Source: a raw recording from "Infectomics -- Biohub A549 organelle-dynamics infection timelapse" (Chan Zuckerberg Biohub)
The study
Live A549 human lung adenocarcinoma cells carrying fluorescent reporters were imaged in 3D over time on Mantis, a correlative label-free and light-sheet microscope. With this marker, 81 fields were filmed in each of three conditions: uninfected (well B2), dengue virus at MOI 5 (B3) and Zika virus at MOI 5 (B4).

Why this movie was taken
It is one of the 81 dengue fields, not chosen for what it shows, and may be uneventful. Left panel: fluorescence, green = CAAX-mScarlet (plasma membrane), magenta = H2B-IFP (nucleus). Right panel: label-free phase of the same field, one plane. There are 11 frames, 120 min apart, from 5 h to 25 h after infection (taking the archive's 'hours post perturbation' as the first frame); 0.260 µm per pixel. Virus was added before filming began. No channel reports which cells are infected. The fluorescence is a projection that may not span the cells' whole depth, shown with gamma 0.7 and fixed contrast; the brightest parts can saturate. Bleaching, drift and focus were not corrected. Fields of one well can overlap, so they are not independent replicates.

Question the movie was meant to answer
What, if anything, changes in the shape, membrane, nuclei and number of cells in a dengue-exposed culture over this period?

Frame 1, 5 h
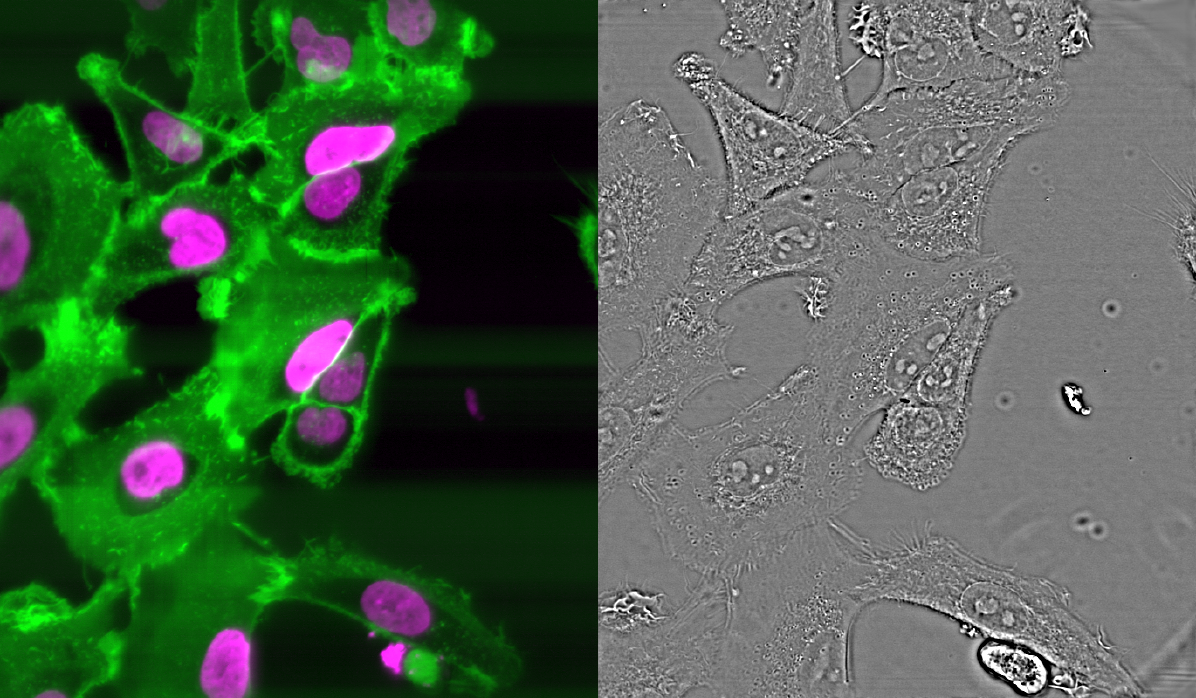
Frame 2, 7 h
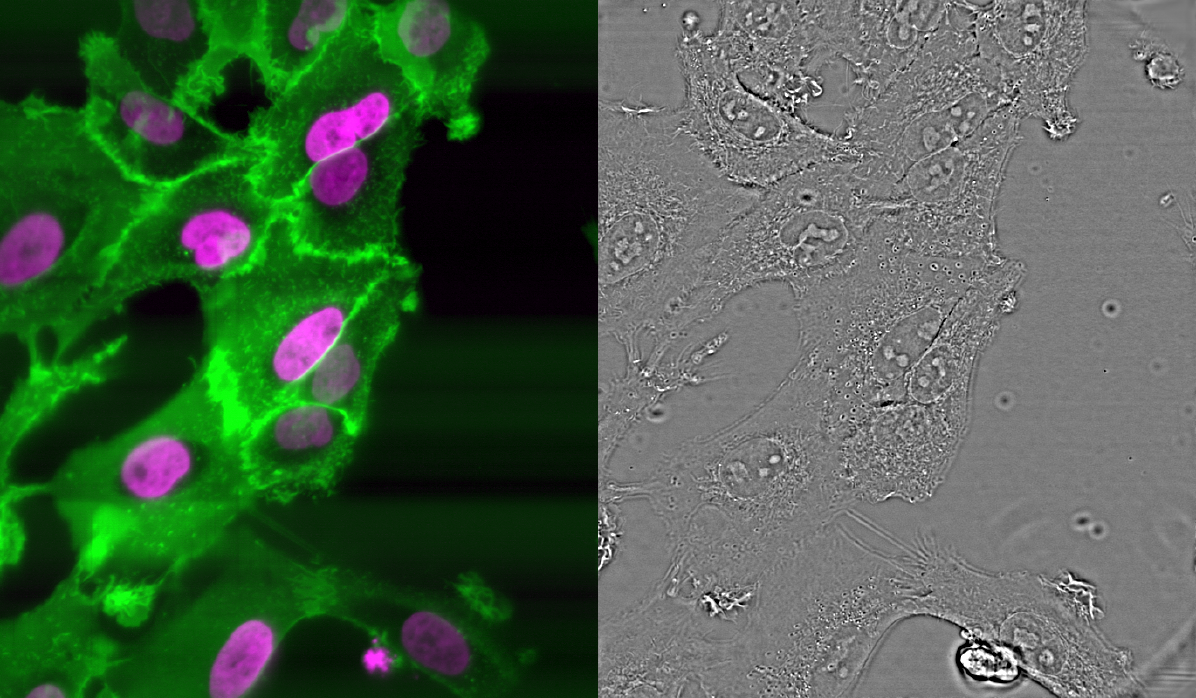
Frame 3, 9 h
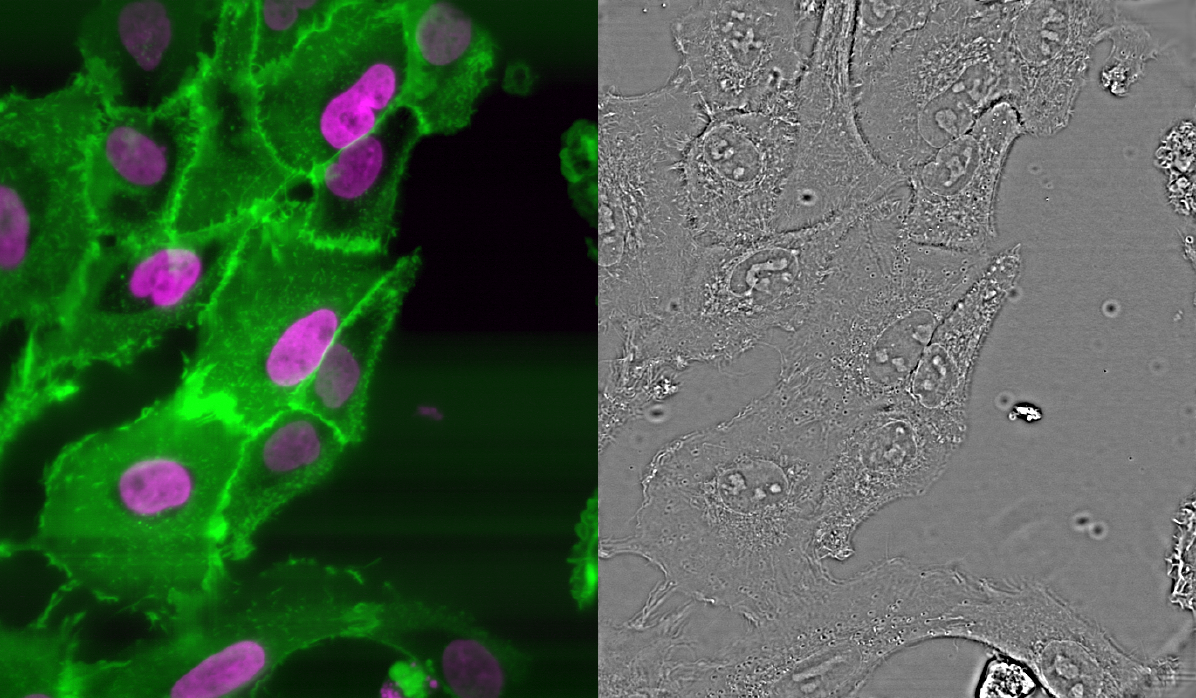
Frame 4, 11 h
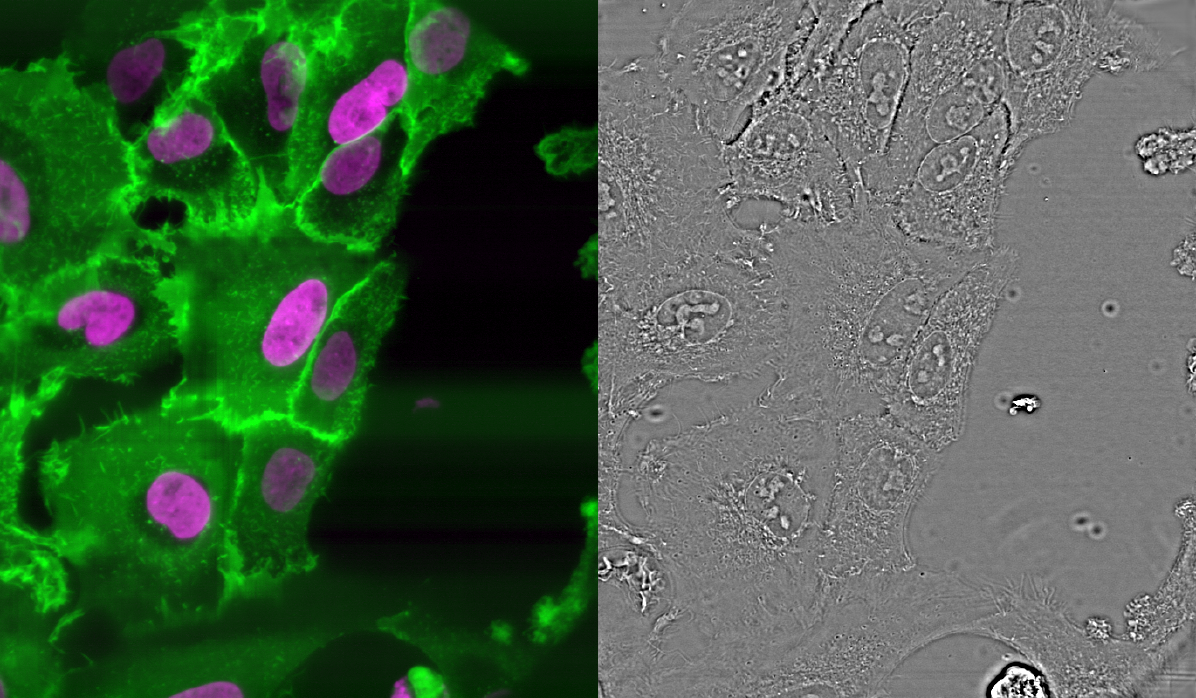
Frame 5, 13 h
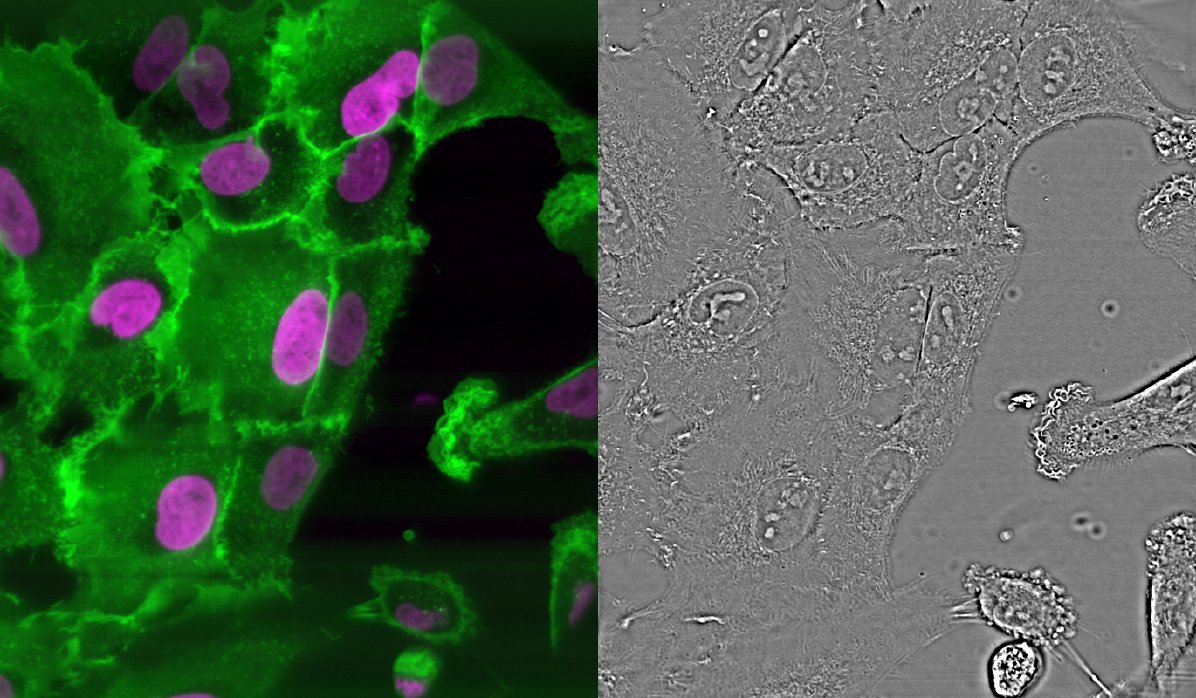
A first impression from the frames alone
Fate seems to sort with H2B reporter level: only dimmer cells divided, while most bright cells were lost or became vacuolated. Frames: the four cells with near-saturated H2B at 5 h and followed into late frames show no division. One is lost by 23 h, one is strongly vacuolated and one mildly vacuolated at 25 h, and the fourth stays intact. The probable divisions (17, 19, 23 h) and the rounded cell at 25 h come from cells with dimmer nuclei, most with a darker CAAX interior. Inference: high reporter load or light absorption could slow cycling or add stress. Alternatively, bright cells may be large, arrested or polyploid, or reporter level may affect infection or light damage. The sample is very small, and the vacuolated left-edge cell seems to have a dim nucleus, so chance is a real explanation. If true, reporter level would confound any score of dengue injury.

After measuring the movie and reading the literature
Bright nuclear label does not rule out division
In one dengue-exposed field none of the four cells with the brightest nuclear label divided and three were lost or vacuolated, but equally bright cells divided in another field, and 19 divisions over six fields are too few to show or exclude a weaker link.

What could not be tested comes first. There is no unilluminated or unlabelled control, no DNA measure and no infection channel, so no cause can be assigned. With 19 divisions in six fields, simulated power to see a halved division rate in the brightest quartile is only 10%.

What is seen: in this dengue-exposed field four sheet cells have the brightest H2B. Values at 5 h are partly clipped, but the four remain ranks 1-4 of 21 nuclei at 21 h, unclipped. None divides. One becomes refractile debris by 23 h, two are vacuolated at 25 h and one looks intact. The reader's description of these four cells is right.

The contrast is less clean than stated. Of three clear dividers, one was at the 68th percentile, so not dim. The 17 h division was not verified. The most vacuolated cell, at the edge, has under half the H2B of the bright cells.

The strict rule fails. In dengue field B3_007002 a cell as bright as these four, second of 23 at 7 h, has divided by 9 h. An 81st-percentile cell divides in an uninfected field. Seven of 19 divisions are in the upper half of brightness. At the pooled rate, four cells followed for about 38 intervals show no division 53% of the time.

Evidence on the other side: the top quartile has the fewest divisions (2/261 v 17/886 cell-intervals; p=0.27), and dividers average the 41st percentile (one-sided p=0.09). Dropping border nuclei leaves 1/193 (p=0.22); adding a bright cell already rounded at 5 h makes 3/261 (p=0.59). Known large-nucleus bias of dividers appears in the percentile test (p=0.002) but not in the quartile test (p=0.17), so a negative quartile test is weak. Integrated H2B is not lower in dividers.

Injury was flagged in 3 of 4 bright and 1 of 17 other cells (post hoc p=0.012), without individual blind scoring. I cannot put this down to proximity: two dim nuclei lie closest to the lost cell and were spared. Elsewhere roughness has no consistent link to H2B, and two deaths were in middle-to-lower-ranked cells.

Projection and display could clip values or add membrane bleed, but not create the lasting rank. Nearest work opened, PhotoFiTT, shows light dose slowing division in CHO cells; reporter brightness against fate was not found in print, and the record is silent. Verdict: true of four cells, false as a strict rule, undecided as a weak tendency, with chance the most likely account of the missing divisions.

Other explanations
1. Brightness marks a slow, large or higher-ploidy state, or division dilutes H2B so frequent dividers become dim (about 25%). For: H2B correlates with nuclear area in all 6 movies (rho 0.10-0.64); weak deficit. Against: dividers have large nuclei too (0 of 19 in the lowest area quartile); a dim cell, id6, has the largest nucleus at 25 h (5555 px, H2B 0.18); integrated H2B spans about fivefold, more than area. Ploidy and dilution untested. 
2. Reporter load or light absorption slows cycling or injures cells (about 10%). For: 3 of 4 affected here. Against: bright division; intact dumbbell cell; two deaths in B3_000004 at the 42-50th and 29th percentiles. Not testable without illumination controls. 
3. Dengue effect or local spread in the injured cells, independent of label (about 5% as the sole account; may add to the injury). For: two of the injured cells and the left-edge cell vacuolate together at 25 h. Against: no infection channel; dim nearest neighbours spared. 
4. Display or projection artefact (under 5% for the brightness contrast). Clipping hides order at 5 h and membrane over a nucleus can bleed in, and projection depth could alter single values, but the four remain the top ranks unclipped for many hours.

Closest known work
Nearest opened: PMC12738901 (PhotoFiTT; passages). Same: imaging light reduces division and increases arrest, with fluorophore excitation named as a source of ROS. Differs: CHO cells, light dose varied, no per-cell reporter level or virus. 
PMC10620154 (passages opened): strong light prolongs mitosis in RPE1 with H2B-mNG; stable cells with low expression were sorted. Differs: no per-cell brightness v cycling in the passages read. 
PMC6199859 (abstract only): drug-induced, large resting polyploid A549 cells; relevant to rival 1. 
PMC8121593 (abstract only): vacuolated monocytic phagocytes after dengue exposure; not A549, no reporter level. 
Left as new: only an unproven association between H2B brightness and fate; no paper found testing it.

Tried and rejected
Integrated H2B: dividers not lower (mean percentile 0.593 of 15, 0.536 of 18). 
Nuclear area as positive control: detected by event percentile (0.727, p=0.002 of 15), and 0/4/8/7 divisions by quartile, but the top-quartile-v-rest test used for H2B misses it (p=0.17), so that test is weak. 
H2B v CAAX beside nucleus: positive in all 6 movies (0.28-0.80), so a dark CAAX interior is not independent evidence; thickness, shared expression or bleed possible. 
Phase roughness as injury score: no consistent H2B trend at 25 h (rho 0.32, 0.33, -0.31, 0.03, -0.67, 0.28); crude, raised by edges and debris. The positive trends in 3 of 4 infected fields (main, B3_007002, Zika; none significant) run in the reader's favour. 
By condition, top quartile v rest: dengue 1/130 v 7/441, uninfected 1/81 v 7/284, Zika 0/50 v 3/161; none significant. 
Divisions were found by eye and not blind to brightness; cell-intervals of one cell are not independent; broken tracks, missed edge events and possible overlap of B3 fields remain.

